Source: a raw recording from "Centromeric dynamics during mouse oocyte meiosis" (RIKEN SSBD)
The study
A collection of confocal time-lapses of mouse oocytes in meiosis, on SUMO, PIAS ligases, Sgo2 and PP2A at centromeres, and on centromeric cohesion.

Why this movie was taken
It is one of several recordings of oocytes expressing a dominant-negative PIAS tethered to kinetochores through a Rec8 fragment and CENP-C. Here the fragment is, by its name, non-cleavable (nc); companion movies use a cleavable one. Left panel: fluorescence, with mNeonGreen on the fusion in green and H2B-mCherry (chromosomes) in magenta, as a maximum projection of 10 planes 2.6 µm apart, so depth is lost and objects at different heights can overlap. Right panel: transmitted light, middle plane only. Field 30 µm, 0.119 µm per pixel; 147 frames about 6.02 min apart, 0 to 879 min. The meiotic stage at the first frame is not recorded. Images are smoothed, gamma 0.8, with one fixed contrast per channel, so a weak channel can show mostly background; bleaching is uncorrected. 18 frames are missing and black. Jumps of the whole field are probably microscope re-centring. The movie was not selected for what it shows.

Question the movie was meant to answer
In an oocyte with this non-cleavable fusion, where is the green signal, does it change over time, and how do the chromosomes behave?

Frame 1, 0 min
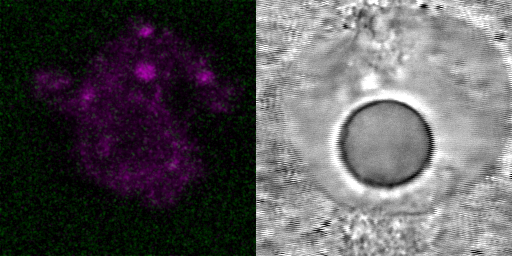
The cell is a mouse oocyte still in prophase I arrest: the transmitted-light plane shows an intact germinal vesicle, about 25 µm across, with a single large, round nucleolus of about 11 µm. H2B-mCherry marks chromatin that is still decondensed, spread as a faint mesh over and around the nucleolus, with a few brighter clumps that are probably clustered pericentromeric heterochromatin. No individual bivalents are visible.

When arrest ends, Cdk1 activation normally dissolves the nucleolus and envelope, and homologues condense into bivalents held together by Rec8 cohesin along their arms. A spindle then biorients them. At anaphase I separase cleaves arm Rec8, while Sgo2-PP2A protects Rec8 at centromeres so that sister chromatids stay paired until meiosis II.

The fusion uses CENP-C to bring a dominant-negative PIAS to kinetochores, which should interfere with SUMO ligation there. Its Rec8 linker should resist separase, so the PIAS part should stay at kinetochores through anaphase I, whereas a cleavable linker could release it. Whether this upsets centromeric protection or segregation is the question.

For now mNeonGreen is no more than noise, with no convincing centromeric foci. The fusion may be too scarce or too dispersed to detect, so its absence from centromeres cannot be concluded.

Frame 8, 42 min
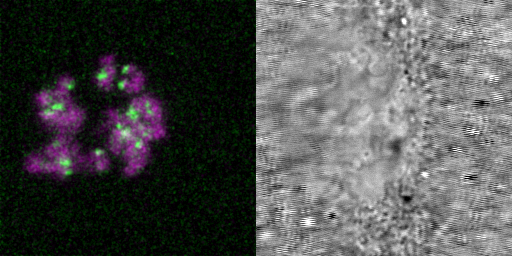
The oocyte leaves prophase arrest: its germinal vesicle breaks down between 24 and 30 min, probably driven by Cdk1. Until 24 min the envelope and the 11 µm nucleolus persist, though the nucleolus has become mottled inside. By 30 min the envelope outline is fading and only a remnant of about 3 µm is left. This shrinks further and is nearly gone at 42 min, while granular cytoplasm moves into the former nuclear space. H2B-mCherry chromatin meanwhile compacts and draws together into separate clumps. Most bivalents are still unresolved, and no metaphase plate has formed.

The fusion reaches chromosomes only after breakdown: mNeonGreen foci are absent at 30 min, faint at 36 and bright on every major clump by 42. They look centromeric, as the CENP-C part predicts. So rapid a rise suggests that existing, diffuse cytoplasmic protein gained access to centromeres, rather than synthesis alone. Cdk1-promoted CENP-C binding could also contribute. The earlier lack of signal therefore did not mean lack of protein.

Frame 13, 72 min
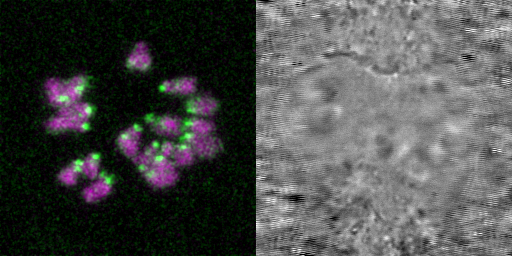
The oocyte enters prometaphase I: its chromatin clumps resolve into compact bodies, probably bivalents, though the largest group still overlaps too much to count. H2B-mCherry bodies separate gradually and spread from about 16 to 20 µm, leaving a chromatin-poor centre. No metaphase plate has formed.

The fusion stays at centromeres: mNeonGreen foci sharpen into discrete, often paired spots at chromosome edges, with no clear loss of intensity after 48 min. From 54 min many foci face the central gap while the arms point outward. In other mouse oocytes, chromosomes similarly gather around a central microtubule ball before biorienting, so microtubules probably pull kinetochores inward here too, although tubulin is unlabelled. Such one-sided orientation is not yet biorientation, and is not by itself a defect.

A smooth, granule-poor zone grows around the chromosomes from about 12 to over 20 µm wide, perhaps as the forming spindle excludes organelles. This weakens the earlier reading that granular cytoplasm simply fills the nuclear space; a shift in focal plane may contribute.

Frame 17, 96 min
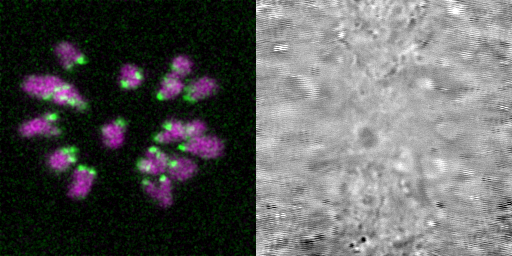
The oocyte continues in prometaphase I, arranging its chromosomes around a growing central structure, probably the microtubule ball, though tubulin is unlabelled. The H2B-mCherry array widens from about 21 to 24 µm, slowing after 84 min, and stacked bivalents part, most clearly in the left-hand cluster between 78 and 90 min. Most bivalents now stand apart, though overlap still prevents a full count of the 20 expected.

Many bivalents lie radially, with paired fusion foci at their inner ends and arms outward. The pairs are probably the two homologues' centromeres, still on the same side and not stretched apart, so most are not yet bioriented. In other mouse oocytes, chromokinesins push arms outward while kinetochores keep lateral microtubule contacts, forming a belt; the same balance could explain this arrangement. One bivalent stays near the centre, perhaps above or below the ball.

The fusion remains at centromeres without clear loss. Nothing yet suggests a PIAS-related defect: homologues remain joined and separase's effect is untested.

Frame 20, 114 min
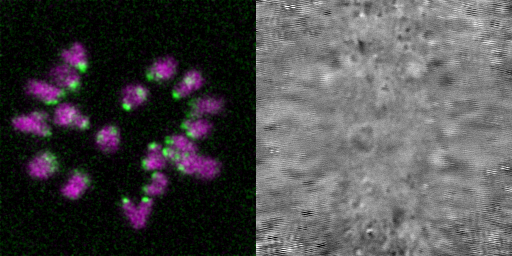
The oocyte is still in prometaphase I, and its bivalents keep spreading out around the central structure. The H2B-mCherry array gains about 1 µm in width and 2-3 µm in height. The left and right groups loosen, so about 18 of the expected 20 bodies can be told apart, with two perhaps hidden in the remaining right-hand overlap.

A V-shaped bivalent at the lower edge supports reading the paired foci as homologous centromeres: mouse chromosomes are telocentric, and here each arm of the V ends in a fusion focus, with the homologues joined at the outer apex, probably by a distal chiasma. Its foci, about 2 µm apart, still both face inward and have barely separated since 96 min, so it shows no sign of biorientation. This is about 85 min after breakdown; in other mouse oocytes, stable biorientation takes several hours.

The foci as a whole are roughly a tenth dimmer than at 96 min, and fewer saturate the display, so the fusion signal has begun to fall slightly. Two lower-left bivalents dim more than the rest, probably because widely spaced planes miss their foci or the chromosomes have turned. Bleaching and real loss of fusion cannot be told apart.

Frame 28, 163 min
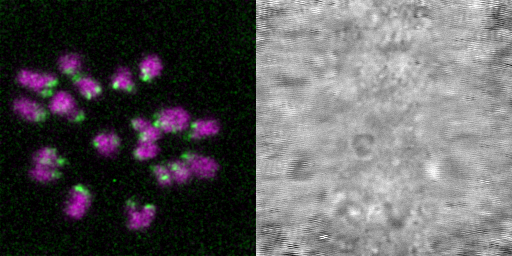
The oocyte stays in prometaphase I, but its bivalents stop spreading and start changing places. The H2B-mCherry array holds at about 24-25 µm wide and 21-22 µm high, so outward and inward forces are probably near balance. A bivalent inside the upper arc moves to the rim by 157-163 min, while the right-hand arc regroups into clusters reaching toward the centre. Such rearrangement could accompany a microtubule ball becoming bipolar, but no spindle axis or metaphase plate is evident.

The V-shaped bivalent still has both centromeres facing inward, about 2 µm apart. The lower-left body opens into two lobes with inward fusion foci: either parting homologues still joined distally, or two overlapping bivalents. The central bivalent turns without lasting stretch. Its outline appears in the middle plane, as does the lower-left body's by 163 min, weakening the earlier idea that it lies above or below the ball.

The fusion remains centromeric but dims slowly: its foci are about 15% weaker than at 96 min while H2B-mCherry is steady. Bleaching of mNeonGreen, or gradual loss or dilution of the fusion, could cause this. About 135 min after breakdown, absent biorientation is not evidence of a PIAS defect.

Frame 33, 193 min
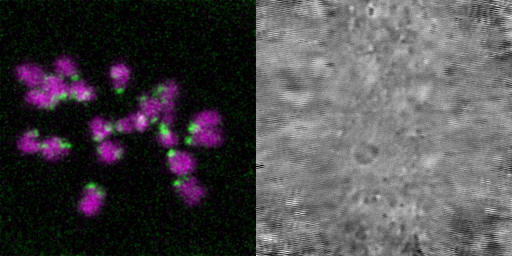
The oocyte is still in prometaphase I, but its ring of bivalents is breaking up as chromosomes travel across the array. One bivalent leaves the upper arc after 175 min and covers about 5 µm in 18 min, ending beside the central one. The V-shaped bivalent slides some 7 µm along the lower rim into the right-hand group. Such directed runs suggest transport along lateral microtubule contacts, probably while the microtubule ball remodels toward bipolarity, although no spindle axis or plate is yet visible.

The lower-left body separates into two lobes nearly 3 µm apart, each with its own fusion foci. This favours two overlapping bivalents over parting homologues, without excluding the latter.

The central bivalent shows foci on opposite sides at 175-181 min, about 2 µm apart, then turns without lasting stretch, so it is not stably bioriented. The fusion remains centromeric, but its foci keep dimming and are now about a quarter weaker than at 96 min, against steady H2B-mCherry. About 165 min after breakdown, this reshuffling does not show a PIAS-related defect.

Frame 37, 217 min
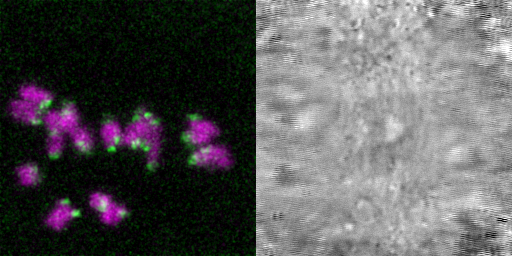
The oocyte begins biorienting some bivalents, and its scattered chromosomes start to gather into a band. Bivalents above the array move down into it and the lower right-hand ones move up, leaving a band about 26 µm wide and mostly under 10 µm deep. This is probably an immature metaphase plate seen roughly edge-on, which would place the unlabelled spindle's axis across it.

The best evidence for opposing pull is right of centre. A thin chromatin rod lengthens from 199 min, with a fusion focus at its leading tip and other foci on the far side of the cluster. Tip to farthest focus is about 9 µm at 211 min, falling to about 6 µm by 217. This suggests strong, fluctuating tension on a bivalent, although overlapping bivalents could exaggerate its length.

Biorientation is incomplete: several bodies remain below the band, one having moved about 6 µm away, and right-hand foci still mostly face inward. The fusion stays centromeric, at the somewhat lowered level it had reached by 193 min. At about 190 min after breakdown, this timing resembles bipolarization in other mouse oocytes.

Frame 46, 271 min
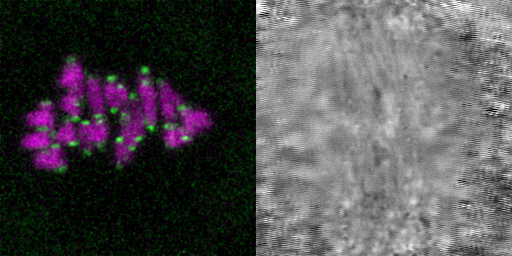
The oocyte builds its bipolar spindle and draws its bivalents into one array. Fibres now run through the middle plane across the band, supporting the predicted spindle axis. The central oval bivalent gives the clearest biorientation: both fusion foci sat at its lower end at 217 min, but occupy opposite ends, about 3.5 µm apart along that axis, by 235-241. The neighbouring thin rod holds foci at both ends, about 5 µm apart, so the earlier 9 µm stretch was probably exaggerated by overlap.

Congression is uneven. Lower bivalents join the band one by one, while one above it runs about 5 µm poleward between 229 and 235 min. At 241 this and one lower bivalent remain near opposite poles. The upper one has probably returned to the array's edge by 247, covering about 6 µm in 6 min. The lower one is still near its pole at 247, about 3 µm from the array at 259, and no longer separate at 271, so both congress. The array is then about 22 µm wide but still 13 µm deep, so this is late prometaphase rather than a tight metaphase plate.

The fusion remains centromeric and has not prevented biorientation, though its foci are roughly 30% dimmer than at 96 min while H2B-mCherry holds. Separase's effect is still untested.

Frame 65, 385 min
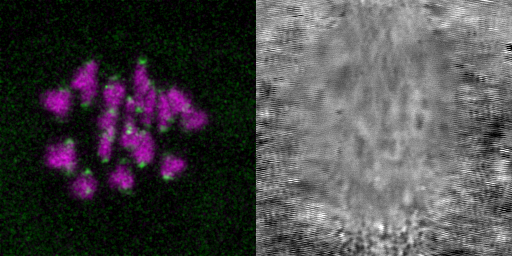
The oocyte fails to tighten its plate and stays in prometaphase I: alignment at 271 min proves temporary. Its array deepens along the spindle axis from about 13 to 18 µm by 349 min and is still about 16-17 µm deep at 385, while narrowing to about 20 µm. Fibres keep the same direction, so this is probably real movement along the spindle, though tilt could add to it. Compact bodies lie toward one pole at 385, including one whose visible fusion focus faces the equator.

Many bivalents remain elongated along the axis with foci at opposite ends, so microtubules still pull on them. The 10 µm rod with several foci at 307 is probably bivalents overlapping end to end. Unbalanced or unstable kinetochore attachments could explain the scatter. About 355 min after breakdown this is loose even against a companion oocyte with the cleavable fusion, whose array is about 10 µm deep at this age. But separase is not yet active, so both fusions should act alike now; expression level, view or oocyte-to-oocyte variation could explain the difference as well as PIAS.

Fusion foci remain centromeric but keep dimming, to little more than half their level at 96 min, with H2B-mCherry steady; bleaching cannot be excluded. No anaphase is visible.

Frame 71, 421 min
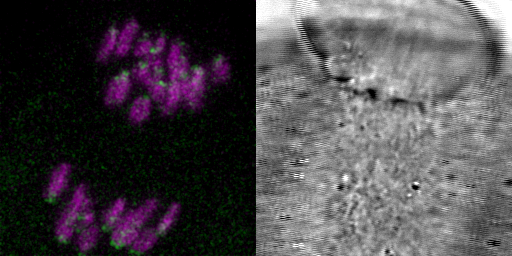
[421 min] The oocyte enters anaphase I without ever forming a tight plate. Bivalents stay scattered along the spindle until 409 min. By 415 thinner bodies lie parallel to the now tilted fibres, and a 10 µm rod with fusion foci at its ends narrows midway, as expected of parting homologues. By 421 two sets lie about 18 µm apart, probably because separase has cleaved arm Rec8 and the spindle has elongated. Onset with unaligned bivalents fits the permissive spindle checkpoint known in mouse oocytes.

One set occupies a bulge about 23 µm wide, probably the forming first polar body; a field shift has brought the cell edge into view. A dark boundary at its base suggests furrow ingression, but its completion is unclear.

Fusion foci persist in both sets, clearest at poleward ends with arms trailing, consistent with the non-cleavable linker. They are dimmer, but so is H2B-mCherry, so this does not show selective loss. The fusion has not blocked homologue separation; overlap and cropping prevent checking equal segregation or sister pairing.

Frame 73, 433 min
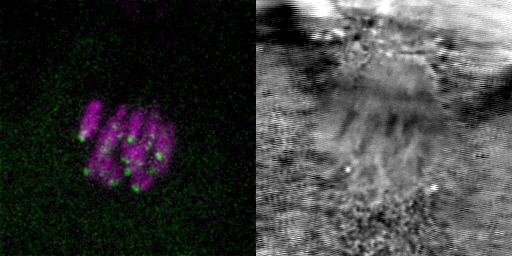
The oocyte carries anaphase I into its late phase: homologue sets move further apart and the retained set gathers toward its spindle pole. Much of the apparent jump is a field shift, but the chromosome-free gap between sets widens from about 5 to 8-9 µm by 427 min, then changes little, probably reflecting spindle elongation. The retained set narrows from about 16 to 11.5 µm over the same 6 min, as expected of fibres converging at a pole. The other set leaves the field, so segregation cannot be counted.

Indentations flank granular material at the polar body's base, consistent with a furrow closing on the spindle midzone, but closure is not resolved.

The fusion remains on the rod-like chromosomes, many with foci at poleward ends and arms trailing. Several foci are rounder and brighter at 433 than at 421, so the earlier dimming was not simply irreversible loss or bleaching; plane sampling probably contributed. Persistence supports separase resistance, without proving it. Sister pairing remains unclear.

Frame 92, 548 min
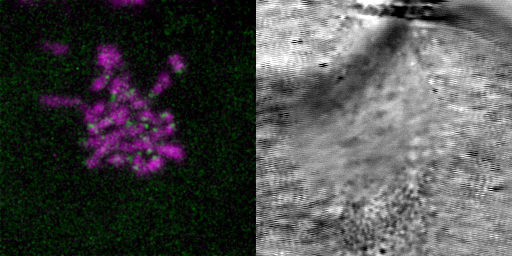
The oocyte passes from anaphase I into what is probably prometaphase II. Its retained set first draws toward the spindle pole: H2B-mCherry rods merge by 470 min into a cap about 10 by 8 µm, without forming a nucleus, and fusion foci brighten as chromatin packs together. By 506 the cap has broken open, with bodies thrown out on both flanks; it spans about 22 µm then and about 25 µm at 518, before drawing back to about 16 µm by 530 as separate, still condensed bodies. Fibres run obliquely through it from about 518, so the spindle has probably been rebuilt, and microtubules may drive this spread.

A rounded boundary encloses blurred chromatin beyond the retained set by 530, suggesting a separated polar body. Some outlying bodies overlie its border in projection, so which cell they belong to is uncertain.

No plate forms by 548. Several bodies lie away from the main cluster, including a thin 5 µm rod without a visible focus, close to that border. These could be uncongressed sister pairs, normal this early, or single chromatids from lost centromeric cohesion; overlap prevents a count.

The fusion persists at many smaller, fainter foci once the cap opens, perhaps as sister centromeres part or chromosomes turn. Retention fits the non-cleavable linker, but whether sister pairing is protected remains unresolved.

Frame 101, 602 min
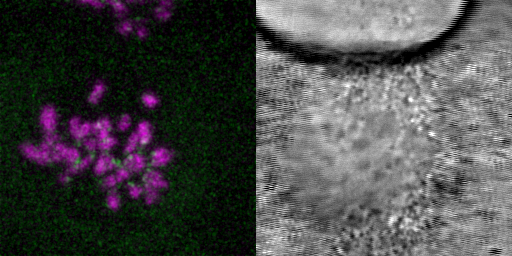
The oocyte remains in what is probably prometaphase II and scatters its chromosomes instead of aligning them. The retained set loosens from 554 min into clumps spread over about 18 by 19 µm by 578, then draws in slightly, to about 15 µm deep, at 602. One body strays about 4 µm beyond the rest at 590 and is no longer there at 602, while a 3 µm body on the polar-body side stays isolated from 554 onward. Fibres lose their clear direction after 554, so the spindle may be tilting or poorly organised.

About three hours after anaphase I onset, the missing plate suggests unstable biorientation. Single chromatids from failed centromeric protection could explain it; so could a spindle defect. About 22-29 bodies are distinguishable, against the 20 expected if every sister pair were intact. This leans toward some single chromatids, but parted sister arms, polar-body chromatin and overlap keep it inconclusive.

Fusion foci persist, often between adjoining lobes, but are faint beside bright H2B-mCherry; bleaching or sampling could contribute.

The polar body's sharp boundary at 602 supports completed separation. The blurred outlying body at 548 lay on its side, so it was probably polar-body chromatin, not a stray of the retained set.

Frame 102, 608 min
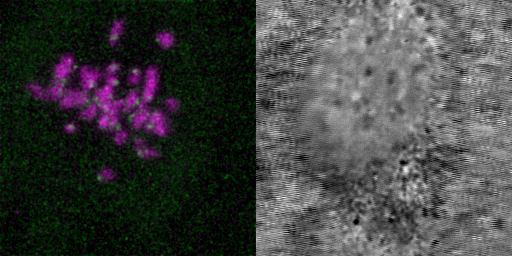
The oocyte still fails to align its chromosomes in what is probably prometaphase II, and the retained set scatters again. Most of the apparent movement is a field shift of about 7 µm, but the set's depth truly grows from about 15 to 19 µm.

A small body of about 2 µm now lies some 5 µm beyond the rest, on the side away from the polar body. If it left the lower cluster, it moved at roughly 0.8 µm/min, compatible with microtubule transport; entry from outside the imaged depth is also possible. Its single visible fusion focus faces outward, suggesting a kinetochore leading poleward. A second small body with one focus parts from the left side. Each holds only about 1.5% of the set's H2B-mCherry, where an intact sister pair should hold about 5% and one chromatid about 2.5%. Single chromatids are therefore likelier than unaligned pairs, though widely spaced planes can miss part of a body. The two bodies on the polar-body side stay isolated.

The fusion remains centromeric, with distinct foci on several bodies and no further loss.

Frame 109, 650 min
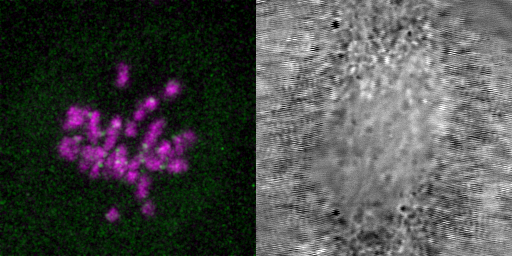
The oocyte briefly orders its chromosomes along one axis but still forms no metaphase II plate. At 614-620 min many H2B-mCherry bodies become parallel rods about 4-7 µm long, so microtubules are probably pulling along a common axis. By 650 fine, faint fibres run the same oblique way, which weakens the earlier idea of a spindle without direction.

Alignment fails again from 638. Small bodies line up toward the polar-body side, forming a chain about 7 µm long at 644, and its outermost member is about 2 µm clear of the next by 650. Others stray on the opposite side, and the whole array still spans about 18-19 µm. Strays at 608 had mostly vanished by 614, so they probably shuttle or leave the imaged depth. Neither side gains a coherent set, so this is not anaphase II.

The fusion persists mainly at foci near the array's middle, often between rods or at their inner ends. Joined sister centromeres could explain this, but so could overlapping single chromatids; cohesion remains unresolved.

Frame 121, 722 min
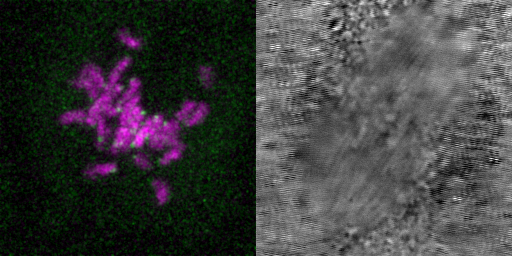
The oocyte now has a clear bipolar spindle in probable prometaphase II, yet still cannot hold its chromosomes on a plate. From 698 min fibres run obliquely through a lengthening granule-poor zone, over 25 µm long by 722, through elongation or turning into the focal plane. This makes an absent spindle an unlikely cause of the scatter. At 710 most chromosomes form a band roughly across that axis, about 17 µm long, but by 722 rods project from it along the fibres again.

Strays persist on both sides: bodies below the array and at its upper edge appear throughout, and at 710 two lie about 20 µm apart toward opposite poles. Neither side gathers a set, so this is not anaphase II. At 710-722 isolated strays each carry roughly 1-3.5% of the set's H2B-mCherry, less than the 5% expected of a sister pair, and a 4 µm one at 722 has one fusion focus, at its equator-facing end. About five hours after anaphase I, unstable attachment of single chromatids is the likelier reading, although incomplete sampling in depth could make a pair look smaller.

The fusion remains in faint foci, many at the band's edges, without further clear loss.

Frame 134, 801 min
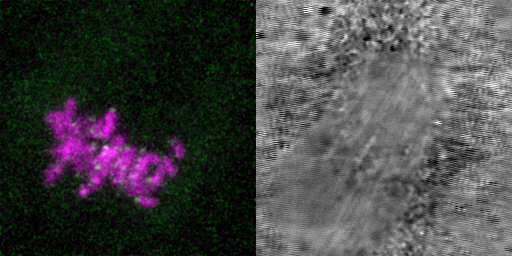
The oocyte repeatedly pulls its chromosomes toward the spindle equator, and only at the end of this interval do nearly all stay close to it. Stray bodies lie on one or both sides until 759 min, most are gathered by 777, several lie outside again by 789, and by 801 nearly all are back in one band. This band lies across clear fibres and is about 17 µm long but still 7-9 µm deep, so it is not a tight metaphase II plate.

One stray, probably the same body from 747 to 789, approaches from about 10 to 6 µm and is no longer separate at 801, perhaps having congressed. It is a slim 3 µm rod with a fusion focus at one end, facing the equator at 759, and carries only about 2-3.5% of the set's H2B-mCherry. A single chromatid, expected to hold about 2.5%, fits better than a sister pair at about 5%. Repeated attachment and error-correcting release could explain the cycling, and merotelic attachment could let single chromatids reach the equator.

About 6.5 hours after anaphase I onset, no anaphase II is seen, consistent with the usual metaphase II arrest. The fusion remains in centromeric foci.

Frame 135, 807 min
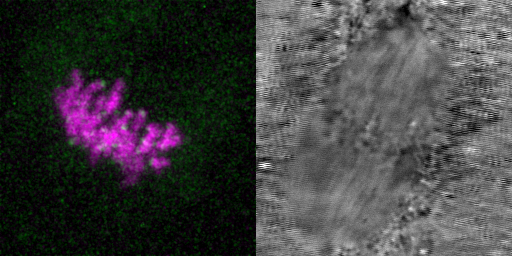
The oocyte draws its chromosomes into a more ordered band across the spindle, continuing the gathering seen at 801 min, but this is still not a tight metaphase II plate. After allowing for a field shift of about 3 µm, the stray at the lower edge, still carrying a fusion focus at one end, moves roughly 1.5 µm toward the band. The rods that hung from the lower left side are no longer separate. The band remains about 16 µm long and 7 µm deep, and fibres are clear in both half-spindles.

Several H2B-mCherry rods now stand parallel to the fibres toward the upper pole, some with fusion foci at their poleward tips; another focus sits at the opposite edge. Kinetochores are therefore probably pulled toward both poles while arms trail. Single chromatids would do this, but so could sister pairs with unresolved centromeres. No chromosome-free gap opens, so this is not anaphase II. The fusion remains centromeric.

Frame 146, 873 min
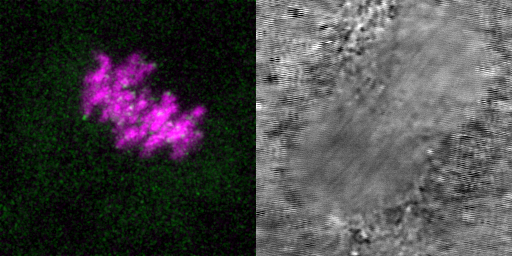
The oocyte's chromosome band loosens and tightens again but is not lost, so alignment holds better than before 800 min without becoming firm. At 831 min bodies lie free on both sides, and at 843 slim rods project toward opposite poles, deepening most of the H2B-mCherry set from about 8 µm at 807 to 11-12 µm. A body is still detached at the lower edge at 861. By 873 nearly all are gathered into a band about 17 µm long and 8 µm deep, still too deep for a tight metaphase II plate.

A slim 3.5-4 µm rod, probably the same one at 843, 849 and 861, keeps a fusion focus at its poleward tip, as expected of a telocentric chromosome pulled toward one pole with its arm trailing. A single chromatid fits, but so does a mono-oriented sister pair with unresolved centromeres.

Fibres stay clear, so unstable attachment remains likelier than spindle loss. Gaps at 849 and 861 do not separate two polar sets, so this is not anaphase II. The fusion persists at centromeres.

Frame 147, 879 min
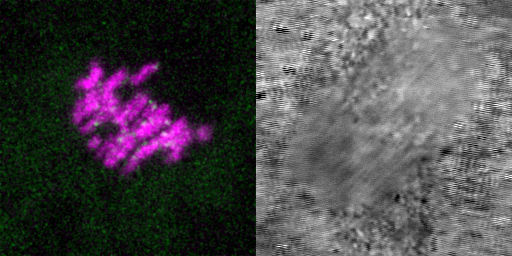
The oocyte loosens its band slightly as the recording ends, still without a tight metaphase II plate. Between 873 and 879 min the merged H2B-mCherry mass opens into parallel rods along the fibres, and the set deepens by roughly 2-3 µm. Microtubules are probably still pulling chromosomes toward both poles. The longest rod, nearly 10 µm, is probably several chromosomes overlapping end to end.

A slim rod of nearly 4 µm now stands apart on the upper-pole side, with its fusion focus at the poleward tip. A similar focus tipped the band there at 873, so neighbouring chromatin probably drew away from it. A small body also juts from the right end. Single chromatids or mono-oriented sister pairs could explain both.

No polar sets form, so about 7.7 hours after anaphase I onset there is still no anaphase II. The fusion thus persists at centromeres to the end, faint but discrete, fitting a separase-resistant linker. Homologues did separate, but later alignment stayed unstable; blaming the fusion or lost cohesion needs matched controls and sister counts.

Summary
Mouse oocytes leave prophase arrest, biorient paired homologues, separate them at anaphase I, and normally hold sister pairs on a metaphase II plate. This oocyte held an intact germinal vesicle until 24 min; breakdown was under way by 30 min. The fusion then appeared at centromeres, and bivalents spread around a central structure, probably a microtubule ball, until about 163 min. They regrouped into a band by 217 min and some bioriented by 235-241 min. The array was most compact at 271 min, then loosened along the spindle. Homologues parted at about 415-421 min without a tight plate, and a polar body formed, probably closed by 530-602 min. The retained set compacted by 470 min without forming a nucleus, then broke open by 506 min, probably into prometaphase II. Its chromosomes repeatedly gathered and scattered, most of the set spanning 12-19 µm in depth, on a spindle whose fibres became clear from about 698 min. From 801 min they stayed in a looser but lasting band 8-12 µm deep. No anaphase II occurred by 879 min.

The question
The movie answers this largely. Fusion foci lie at chromosome ends or edges, consistent with centromeres: absent at 30 min, bright by 42 min and strongest at about 50-100 min. They then dim steadily, to little more than half by 385 min, while H2B-mCherry holds. Companions with the cleavable fusion dim similarly before anaphase, so this is not the linker; bleaching is a likely contributor. Foci persist through anaphase I and to 879 min. In one companion with the cleavable fusion they fall by more than half across anaphase I and stay faint; in another they are nearly gone in meiosis II. The construct's name puts mNeonGreen on the PIAS side of the linker, so persistence here supports PIAS retention, without proving it.

Homologues separate, but alignment is loose before anaphase I and unstable afterwards. Stray bodies in meiosis II are mostly too small for sister pairs, so some cohesion was probably lost. Equal segregation and causation by the fusion remain unresolved.

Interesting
1. Slim rods with one terminal fusion focus repeatedly leave and rejoin the band. Isolated strays mostly hold 1-3.5% of the set's H2B-mCherry, whereas isolated bodies in a cleavable-fusion oocyte hold 4-5%, as expected of one pair in 20. Most are therefore probably single chromatids; sparse depth sampling is the main doubt. In other mouse oocytes, removing centromeric cohesin also yields single chromatids after meiosis I (PMC8629431). Chromosome spreads with centromere counts, plus Rec8 and Sgo2 staining, would test this against cleavable and PIAS-inactive controls.

2. Bivalents loosen after 271 min, yet anaphase I still begins, as a permissive checkpoint allows (PMC3898714). Most of the array is 13-15 µm deep, against about 8-12 µm shortly before anaphase in three cleavable-fusion oocytes and about 12-13 µm in two other non-cleavable ones. Separase is inactive then, so the linker should not matter; expression level, viewing angle or chance are as likely. Tests are cold-stable microtubule staining, Mad2 imaging and matched expression.

3. The fusion loads onto centromeres within roughly 12 min of envelope breakdown. Cytoplasmic protein may gain access, or Cdk1 may promote CENP-C binding. The timing is solid; the mechanism is a guess. Adding a nuclear import signal, mutating Cdk1 sites in the CENP-C part, and FRAP could separate these.

